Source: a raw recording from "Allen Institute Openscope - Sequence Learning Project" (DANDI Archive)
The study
Head-fixed mice on a running wheel passively watch three 2 s natural movie clips (A, B, C: greyscale close-ups of mice and surroundings) while two-photon microscopy images four visual cortical areas at two depths each. Random-order sessions come before and after training sessions with the fixed order A-B-C.

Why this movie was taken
It is one of many recordings, collected to ask whether cortical neurons come to predict a learned sequence, and whether this is common to several areas; this excerpt was not chosen for what it shows. Awake male mouse 683238 (102 days, Cux2-CreERT2;Camk2a-tTA;Ai93), anteromedial visual cortex (AM), 281 µm deep, 5 min into a training session, repeats 49-59 of 500, two earlier training sessions on record. GCaMP6f in upper-layer excitatory neurons brightens when a cell fires. Left: fluorescence. Right: same field as dF/F against each pixel's median in this clip, 0% black to +99% white, extra smoothing; flickering speckle is noise. 142 frames, about 0.42 s apart (4 raw frames averaged), 0-59.32 s; 1.21 µm per pixel. Single plane, motion-corrected; may be rotated or mirrored. Clips run back to back: C is on at 0 s; A starts at 0.8 s and every 6 s after, B at 2.8, C at 4.8, likewise. Mean running speed 0 throughout.

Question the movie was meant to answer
Which cells, if any, change brightness, when, and does their activity bear any relation to the clips or their order?

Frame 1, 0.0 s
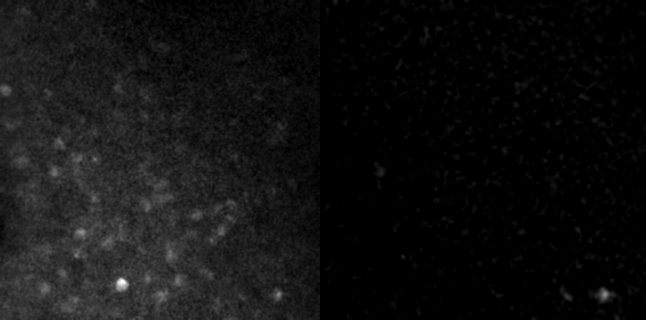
These are upper-layer excitatory neurons in AM, a higher visual area that receives input from primary visual cortex and other cortical and thalamic sources. When such a neuron spikes, calcium enters through voltage-gated channels and binds GCaMP6f. The rise takes tens to hundreds of milliseconds and the decay is slower, so at 0.42 s per frame a short burst should appear as one or a few bright frames. The experiment asks whether these cells simply respond to each clip, or come to fire according to its place in A-B-C, for example before an expected clip. This mouse already has two training sessions, and it is sitting still, so running should contribute little.

Late in clip C, 0.8 s before A, the population is mostly quiet. One neuron near the field's edge is clearly above its own median in dF/F, with a fainter rise beside it and a weak one in a cell on the opposite side; the first has probably fired recently. The brightest soma in raw fluorescence shows no dF/F signal, so it is at its usual level, whether from strong expression, high resting calcium or steady firing. A single frame cannot link any of this to clip C; recurrence every 6 s would be the test.

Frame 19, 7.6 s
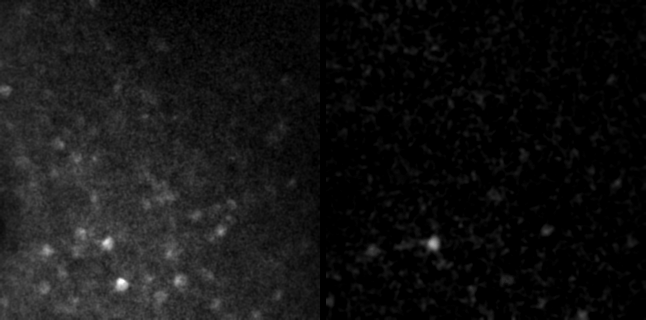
AM is firing sparsely, with different neurons active at different moments rather than the whole population rising together. Two neighbouring cells brighten about 0.5 s into A. By 0.9 s at least two more have joined, with a weak diffuse rise that is probably neuropil. One of these is near the top of the scale from 1.3 s to the end of A, probably with a burst, and is back near its median 1.0 s into B, when a single cell near the far edge is active. A neuron at the field's margin is bright just after C begins, peaks at 0.7 to 1.1 s and is still bright at 1.5 s. That plateau outlasts the usual GCaMP6f decay, so it probably kept firing. A further cell joins late in C and is only a faint remnant 0.8 s into the next A, when a new one is bright.

This could be selectivity for particular moments of the clips, or spontaneous firing. The first recurrence does not favour locking: the edge neuron active late in the first C is quiet at 6.3 s, and the early-A pair is not clearly up at 7.6 s. The constantly bright soma stays at its own baseline.

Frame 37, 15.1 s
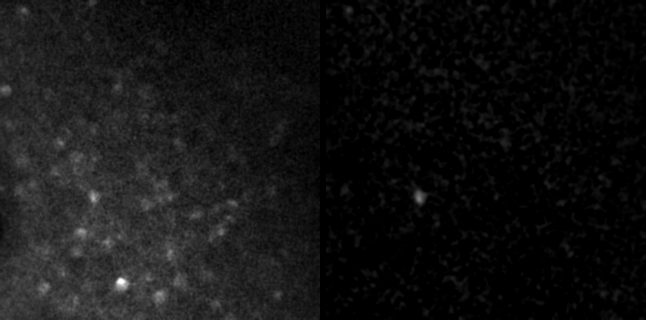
AM keeps firing sparsely, with the active set turning over from clip to clip, but some neurons now hint at recurrence. The cell bright 0.8 s into A at 7.6 s is brighter still as A ends, fades to a trace in mid-B and is up again 1.1 s into the next A. It also rises just as much at the start of C, so any preference for A is not exclusive. Two cells that fired together 0.9 s into the first A are up together again in this one, but about 0.7 s later in the clip. Two repeats could be chance.

At the A-to-B switch, one of that pair, near the field's edge, still glows from late A, and another cell near an adjacent edge joins it. Visual input takes tens of milliseconds to reach AM, so the first fired before B and the second probably did. Neither is clearly up 0.3 s into the next B; one different soma is bright instead.

A new set follows within B. Several neurons are up by 0.5 s, and by 1.3 s three somas are bright together, two of them active since 0.5 s and one new. All three are near baseline early in C, so they probably fired briefly. Shared drive from the clip or local recurrent input could explain this; the next mid-B will test it.

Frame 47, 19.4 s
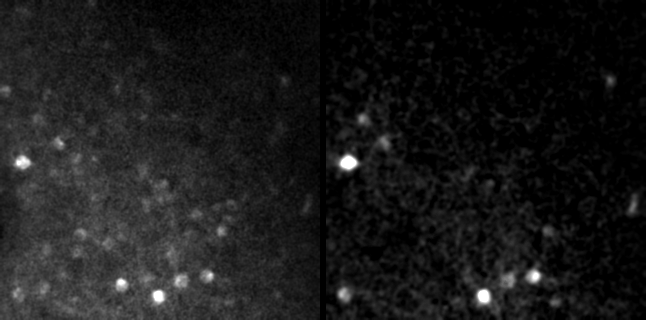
AM stays sparse through B and C, then many neurons become active together early in A. One neuron toward the field's edge is active at 1.2 and 1.6 s into B and fading early in C, when a central neuron brightens and is back at baseline 0.9 s later. The mid-B trio does not return as a group: two of its cells stay at baseline. The third, near the middle of the field, fires again 0.8 s into B, close to its timing in the previous B. That makes it a candidate for a response to B, though two repeats could be chance.

By 0.6 s into A, about a dozen scattered structures are bright, three of them near the top of the scale, and a weak diffuse rise may reflect active neuropil. Two of these cells were already up late in C, and a few more were rising 0.1 s into A, but most joined after that. No earlier A recruited so many, so the clip alone does not explain it. Shared recurrent input or a brief arousal change without running is plausible, though a small focus shift could contribute. The next early A will test recurrence.

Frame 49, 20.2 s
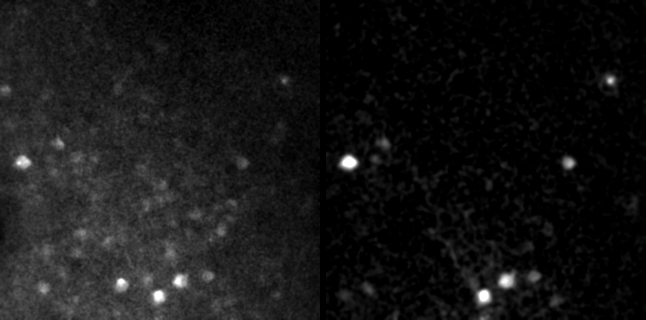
The early-A burst of shared activity is breaking up into separate time courses. By 1.4 s into A, the elongated structure at one edge, a corner soma and a cell near the strongest edge neuron have faded close to baseline, and most of the diffuse neuropil rise is gone. GCaMP6f decay after brief firing would explain this.

Other neurons are still firing or only starting. One soma climbs from weak to strong by 1.0 s into A and stays high while its neighbour steadily fades, so the local group is staggered rather than synchronous. The strongest edge neuron dips, then rebrightens, probably with a second burst. Another soma stays near the top of the scale, and a faint line running toward it could be its dendrite. A cell silent at 1.0 s is clearly active at 1.4 s, and a distant one strengthens.

These opposite changes make a focus shift a poor explanation. Sequential drive by A's content and spontaneous recurrent activity both remain possible.

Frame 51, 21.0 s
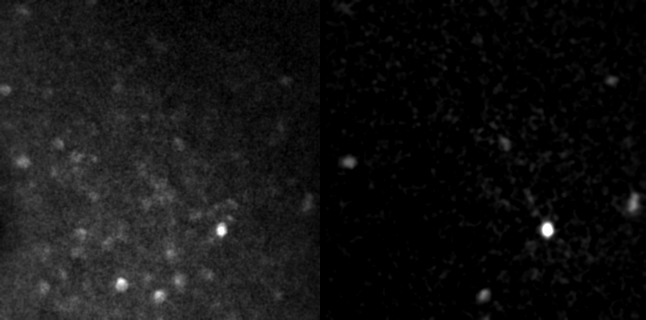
The early-A ensemble is falling silent, and a different neuron takes over at the A-to-B switch. Most cells that were bright at 1.4 s into A fade steadily without rebrightening. The isolated cell that had joined last is barely visible 0.4 s later and gone by 0.2 s into B, as expected if it fired briefly and GCaMP6f then released its calcium. The strongest edge neuron and the soma with the suspected dendrite still glow weakly, probably because their larger calcium loads take longer to clear.

Meanwhile one soma goes from a trace to a moderate signal by 1.8 s into A, then to the top of the scale just into B, probably with a burst of spikes. A faint process beside it may be its dendrite. Its rise began before B, so B cannot have started it, though B's onset could have added to it. Late-A content, anticipation and spontaneous firing all remain possible. An elongated marginal structure, probably the one that had nearly faded, also rises before the switch.

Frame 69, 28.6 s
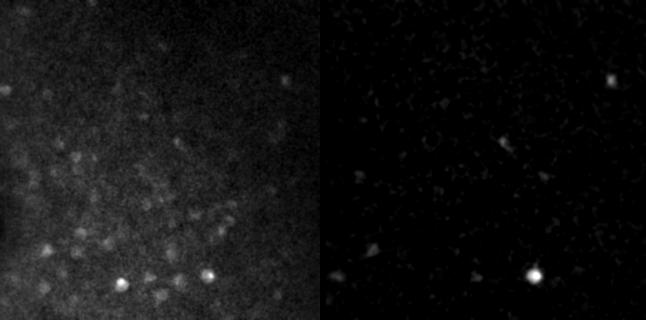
AM returns to sparse, rotating activity, and one central neuron now stands out by firing in every recent B. It is weak 0.7 s into the last B and strong 0.5 to 1.0 s into this one, matching the delays at which it fired in the two Bs before. Between clips B it returns to baseline. Four successive repeats with similar timing favour drive by B's images, or by B's place after A, over chance.

The neuron that surged at the last A-to-B switch behaves differently. It dims by 1.5 s into B, is back at the top of the scale by 1.9 s, probably with a new burst, stays there through most of C, then declines through A. At 0.5 s into the next B it is only a trace, so neither late A nor B's onset reliably drives it.

A recruits a smaller group than last time: about seven cells are up at 0.4 s, five strongly, thinning to about four by 1.3 s. Of the four cells bright at A's onset, three were already active in C; the fourth fired within one averaged frame of the switch, too close to assign to either clip. Another soma is moderate in A, faint early in B and very bright from 1.4 s, probably from renewed firing.

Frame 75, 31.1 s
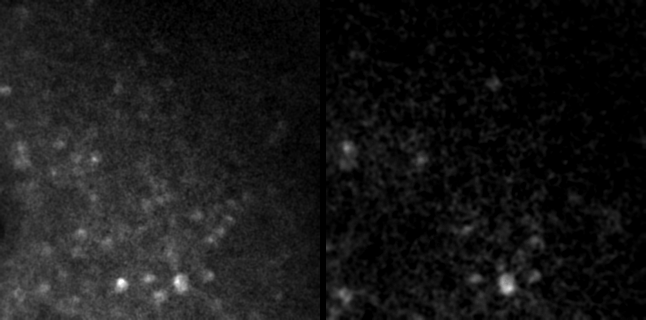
AM hands activity from one neuron to another through C, then shows a weak, wider rise as A begins. The soma that was very bright late in B roughly halves by 0.2 s into C and fades further, as expected after brief firing. A nearby cell rises by that same time and stays moderate for over a second, so it probably kept firing; a distant marginal neuron brightens again at the start of C and then fades slowly. A third soma jumps from baseline to the top of the scale 1.1 s into C, probably with a burst, holds, then drops by 1.9 s.

Another neuron starts as a trace 1.5 s into C, is clear just before A and only slightly stronger 0.3 s into it. A cannot have started this rise; late-C content, anticipation or spontaneous firing could. The soma right beside it, silent just before A, has also lit up by 0.3 s, early enough after the switch to be a response to A. At that moment several scattered cells and a diffuse background brighten, probably including neuropil. This faintly echoes the earlier early-A event, with weaker cells, and a small focus shift could contribute.

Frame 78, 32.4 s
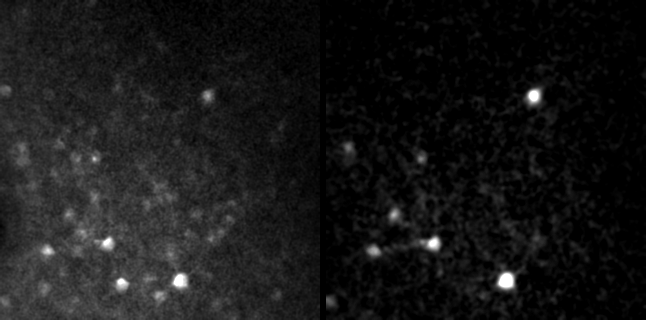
AM turns the weak, wide rise at A's onset into a large but staggered burst of firing. Of two touching somas, the one that began rising late in C fades steadily from 0.3 s into A, while its neighbour, which started only after A began, reaches the top of the scale by 0.8 s and stays there, so it is probably still firing. Fine processes radiating from this second cell are probably its dendrites. A central soma and a weaker neighbour also brighten by 0.8 s, then fade to near baseline by 1.6 s, as expected after brief firing. The diffuse signal, probably neuropil, also subsides.

Other cells start later. One peaks near 1.2 s and is already declining, while two widely separated somas become clear at 1.2 s and very bright by 1.6 s. A thin process joins one of these to the declining cell's vicinity, but its owner is uncertain.

A focus shift poorly explains such opposite courses. This early-A event involves about as many strongly active cells as the one at 19.4 s, though fewer reach the top of the scale, so A may contribute, but spontaneous recurrent activity remains plausible.

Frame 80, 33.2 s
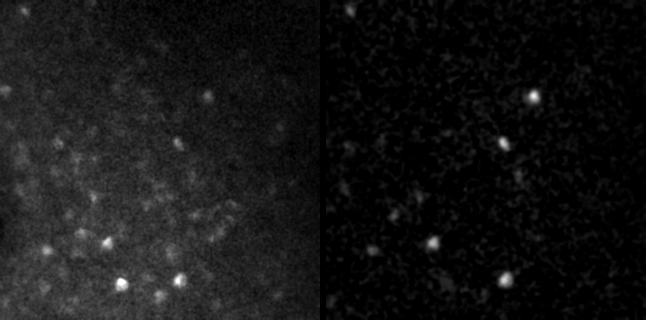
AM lets its late-A activity die away across the switch to B, while its central B-active neuron fires again. That soma is at baseline at B's onset and strong 0.4 s later, probably with a short burst. It has now done this in five successive Bs, each time 0.4 to 0.8 s after the onset and with almost nothing in between. A response to B's images explains this better than spontaneous firing. B always follows A here, so its place in the sequence could contribute too.

The three strongest somas dim from near the top of the scale at 1.6 s into A to clearly weaker levels 0.4 s into B, and none rebrightens, as expected if firing has stopped or slowed and calcium is being cleared. The thin process beside one of them shrinks to a short stub next to the brighter soma by the switch, then vanishes. That weakly favours its being this cell's dendrite. A corner neuron and a marginal one already rise at the onset itself, so they probably fired as A ended. The corner cell stays up; the marginal one fades.

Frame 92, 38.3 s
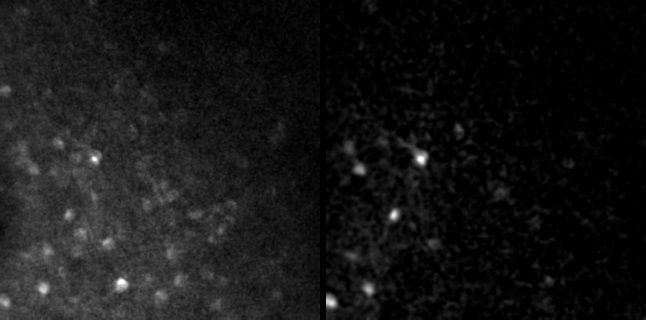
AM falls almost silent in mid-C, then activity builds again through A. The neurons active 0.4 s into B have mostly stopped by the start of C. One soma near the field's edge goes from weak to the top of the scale by 1.3 s into B, probably with a burst, then fades over about 2 s as its calcium clears. By 1.0 s into C its remnant is almost the only somatic signal above median, and even the diffuse signal is low.

Late in C, two cells near the margin brighten, too early for A to have driven them. By 0.6 s into A, several scattered somas and the diffuse background, probably neuropil, rise weakly. By 1.5 s, one of these somas reaches the top of the scale with a faint process, perhaps a dendrite, while another neuron becomes strongly active.

This third wider early-A rise modestly strengthens the case that A contributes, whether through its images or its place after C. Spontaneous fluctuation remains possible, since earlier A repeats recruited fewer cells.

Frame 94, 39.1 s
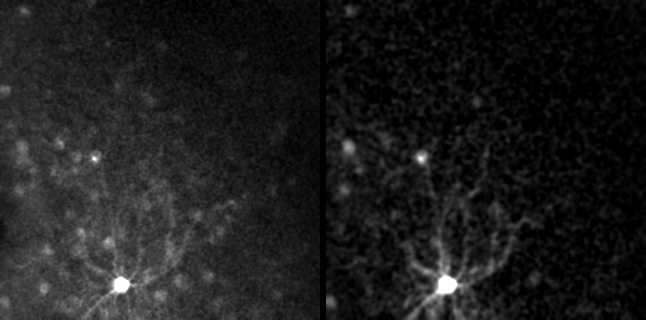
One neuron fires intensely across the A-to-B switch and fills much of its dendritic tree with calcium, while the late-A cells fall quiet. It is the constantly bright soma that had stayed at its own baseline, so its GCaMP6f was not near saturation. Strong expression fits that resting brightness and would help reveal its fine branches, though steady firing is not excluded.

Its soma and one side's dendrites already glow 1.9 s into A. By 0.3 s into B the soma exceeds the scale and many branches are visible well over 100 µm away, probably because a sustained burst of spikes back-propagated and opened dendritic calcium channels. Local dendritic spikes could add to this. B cannot have started the rise, but may have amplified it; earlier switches did not recruit this cell, so reliable locking is unlikely.

Most other late-A somas fade, although one near the edge brightens. Movement or refocusing alone poorly explains such a large, cell-specific rise.

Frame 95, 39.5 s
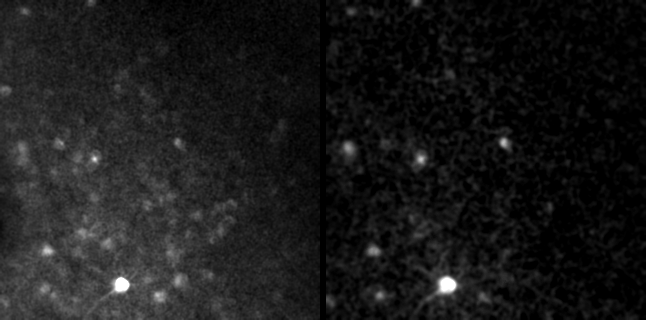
The strongly active neuron has probably stopped or slowed its burst, and its dendrites lose their calcium signal before its soma does. By 0.7 s into B, the long branches fall from about 26% above baseline to 10% within one 0.4 s step, leaving only faint stubs and one process on the far side, while the soma still exceeds the scale. Thin dendrites have a high surface-to-volume ratio, so pumps and exchangers clear their calcium quickly; the soma has more to clear, and its true decline is hidden by the clipped display. A slight focus shift could exaggerate the loss of fine branches.

Meanwhile at least three separate somas, plus one cut by the field's margin, rise from near baseline, probably with short bursts. They were not up 0.3 s into B, so B's images could have driven them. For one of them this is the likely reading: it is the central neuron that fired at a similar delay in each of the five preceding Bs. For the others, spontaneous firing fits equally well. Two neurons already active persist, one slightly dimmer.

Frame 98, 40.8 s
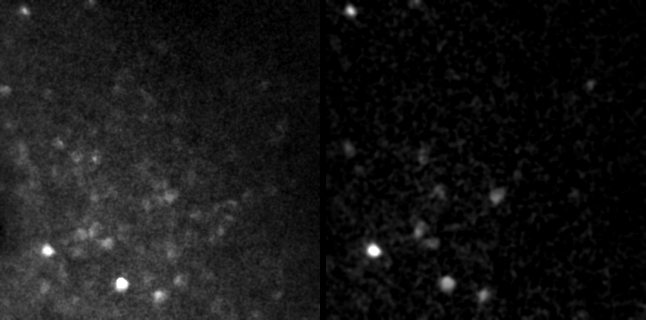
AM now hands activity to a few other neurons through the second half of B, while the neuron that lit its dendrites winds down. Its soma drops below the top of the scale from 1.2 s into B and keeps falling until the switch to C, now that clipping no longer hides it. A steady decline without a rebound fits slowed or stopped firing and calcium clearance.

Two somas jump to the top of the scale by 1.2 s into B, probably with bursts. The one beside the dendrite-bearing cell fades by the switch, whereas the other stays near maximum for 0.8 s and is probably still firing. A distant cell flashes at 1.2 s and is gone by the switch, while the corner neuron climbs until 1.6 s and then dims. Cells active at 0.7 s mostly fade.

These staggered courses argue against one shared event, but B's changing images could drive different cells in turn. A central soma brightens within one averaged frame of C's onset, too close to the switch to assign to either clip.

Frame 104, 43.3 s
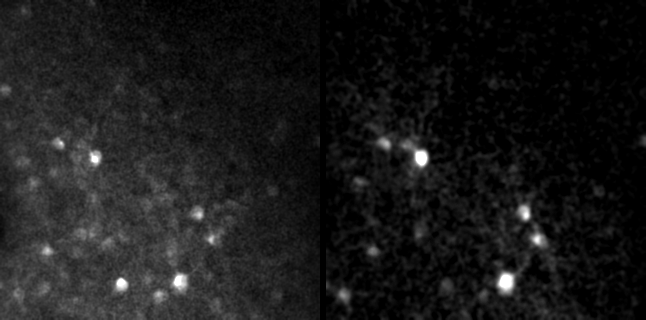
AM stays busy through the first half of C, quietens, then several neurons fire together about 0.5 s into A. At 0.9 s into C about ten cells are active at once: a central soma jumps to the top of the scale, the soma beside the dendrite-bearing neuron brightens again, and others rise with them, so group firing is not confined to A. Most fade over the next second. The dendrite-bearing neuron declines slowly and the corner cell dims, as expected while calcium clears, whereas the cell that stayed bright into C dips and rebrightens at 1.7 s, probably with new spikes.

By 0.1 s into A, one soma active since mid-C is still moderate and another shows only a faint rise. Both reach the top of the scale 0.4 s later, probably with bursts, and two further somas become strong. A thin process from the second soma runs toward these two and may be its dendrite. A weak diffuse rise again suggests neuropil.

This is the third successive repeat with an early-A rise, which strengthens the case for a contribution from A. Because participation varies and a comparable group has just fired in C, image content, A's place after C and recurrent activity cannot be separated.

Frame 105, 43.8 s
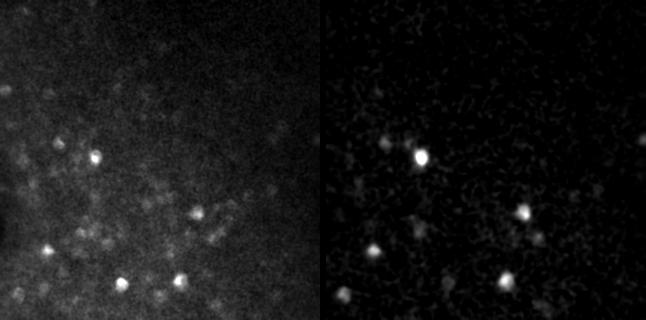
AM again breaks its early-A event into separate time courses, as after the earlier ones. By 1.0 s into A, one neuron near the field's edge goes from weak to strong, probably with new spikes, and a cell near the corner rises slightly. The soma active since mid-C stays at the top of the scale, so it may still be firing, although clipping could hide a decline. One of the two further somas holds steady, while its neighbour drops from strong to weak, as GCaMP6f would after a very brief burst.

The other top-of-scale soma dims a little, and its thin process sinks into the noise. Faster clearance in a thin dendrite would explain this, so it modestly supports that assignment. The diffuse signal, probably neuropil, also subsides, suggesting that the shared input was brief. A small focus shift could add to these losses but would not readily explain the edge cell's rise. A's changing images or recurrent activity could produce this staggering.

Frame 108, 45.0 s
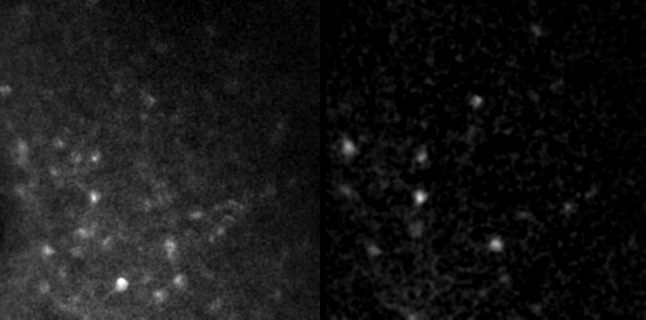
AM lets its early-A activity die away, while other neurons fire late in A and around the switch to B. The soma at the top of the scale 1.0 s into A falls steadily to weak by 0.2 s into B. Its firing has probably stopped or slowed, leaving calcium to clear. Two other strong somas sink to near baseline, the edge cell fades later, and the corner cell is already gone by 1.4 s into A.

A marginal neuron rises by 1.4 s and stays up, so it is probably firing repeatedly. Another flashes at 1.4 s and vanishes, and a more isolated cell appears at 1.8 s and persists. Two somas then jump from baseline 0.2 s into B, probably with short bursts. A fast response to B is possible, but so is firing at A's very end or spontaneous activity.

Fine processes also show faintly near the dendrite-bearing neuron without a rise in its soma, so a small focus shift is more likely than a new burst.

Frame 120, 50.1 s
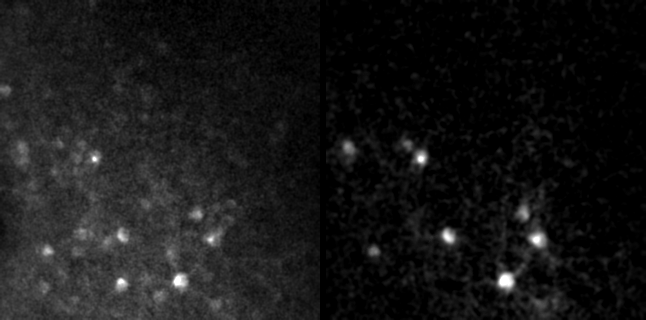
AM narrows to a few active cells through B and C, nearly falls silent, then recruits a new group during A. The somas bright 0.2 s into B are mostly near baseline 0.9 s later, as expected after brief firing. Within this sparse B, the central neuron seen in the six Bs before fires again at 0.6 s, more weakly than before, so its timing is kept while its strength varies. In mouse V1 too, neurons fire brief episodes at fixed moments of a repeated movie with variable gain (PMC8397750). By 1.1 s one neuron near the field's edge exceeds the scale. It has now been strong in the middle of three successive Bs, but it also fired in A, so it is less selective. It stays very bright to 0.7 s into C, so it probably kept firing, then fades. A nearby marginal cell peaks late in B and decays faster.

At 0.4 s into A, two neighbouring somas lead and a few others barely rise. By 1.3 s, four somas are near or at the top of the scale, three of them up from near baseline, with a faint process between two and a weak diffuse rise, probably neuropil. This fourth successive rise in A favours a contribution from A or its place after C, but its slower build-up argues against a fixed-latency onset response.

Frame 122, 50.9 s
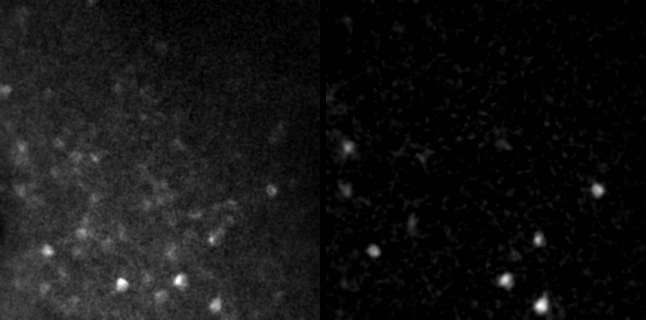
AM lets its late-A group break up while other neurons take over across the switch to B. One soma that was strong 1.3 s into A is almost at baseline 0.4 s later, and another falls from near the top of the scale to weak and then to a trace, as GCaMP6f would after very brief firing. The pair linked by a faint process lasts longer: one brightens further by 1.7 s and both dim just into B, probably as firing slows. The process and the diffuse signal, probably neuropil, fade too.

Meanwhile a cell nearer the margin rises from weak to strong by 1.7 s, then dims. An isolated soma and one near the field's edge, the first barely visible and the second weak at 1.7 s, become strong 0.1 s into B, probably with bursts. Those traces precede B, so B is unlikely to have started them. The isolated soma is not the one that appeared late in the previous A, which stays quiet, so this is no recurrence. Late-A content, anticipation and spontaneous firing remain possible; these opposite courses make a focus shift insufficient.

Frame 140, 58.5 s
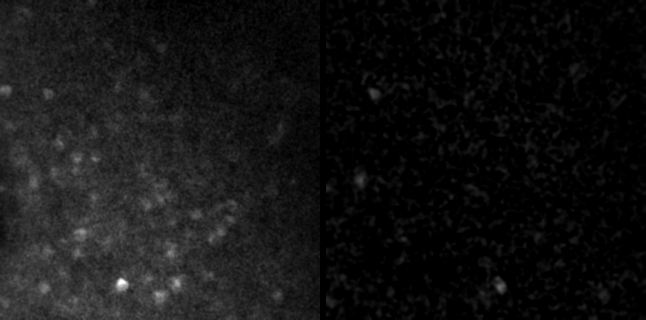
AM narrows to isolated strong bursts through B and C, then stays quiet when another rise in A might have been expected. At 0.9 s into B the central B-active neuron is again strong, its eighth successive B. By 1.4 s another soma exceeds the scale, with short processes that are probably its proximal dendrites; it is moderate 0.6 s into C and gone by C's end, as expected while calcium clears. A cell moderate at B's onset is near baseline mid-B, then at the top of the scale from late B into C, probably with a fresh burst, and a marginal neuron joins it early in C. A third soma exceeds the scale just before A, too early for A to drive it, and is weak 1.3 s later.

At 1.2 s into A only faint signals remain, whereas four somas were strong at nearly the same moment of the previous A. Only around the switch to B do about five cells fire together, too close to the switch to assign to either clip, and they mostly fade by 1.7 s. The B-active neuron stays at baseline through this B. Failure of A's rise and of this cell in the same repeat suggests that clip-linked drive depends on internal state, although chance is possible. Nothing here demonstrates sequence prediction.

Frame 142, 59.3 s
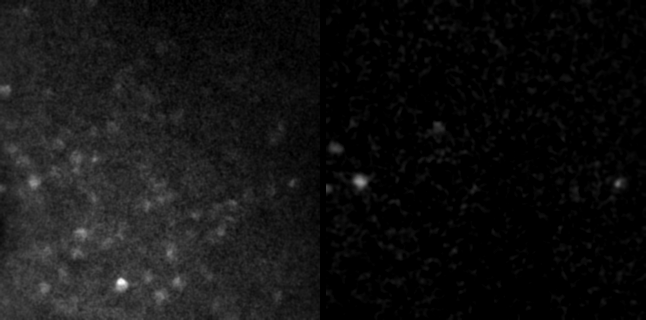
AM ends the clip still sparse, passing activity from late-B cells to a few neurons early in C. Two somas active late in B fade, one to baseline by 0.1 s into C and the other through a trace to baseline by 0.5 s, as expected after brief firing.

Meanwhile a soma near one edge, already weak late in B, strengthens steadily to a clear but unclipped signal 0.5 s into C, probably with added spikes. C cannot have started this rise, though it may have boosted it. An isolated cell near the opposite edge becomes moderate between 0.1 and 0.5 s, while a marginal and a more central soma rise faintly. This timing allows a response to C, but no later repeat can test it. Losses and gains in different cells do not suggest one focus shift.

Over ten repeats, the clearest clip relation is one central neuron that fired in eight of ten Bs, always 0.4 to 1.0 s after onset. A recruited new activity more often than the other clips, but with varying participants and a weak last repeat. Most other firing could be spontaneous or state-dependent, and sequence prediction is undemonstrated.

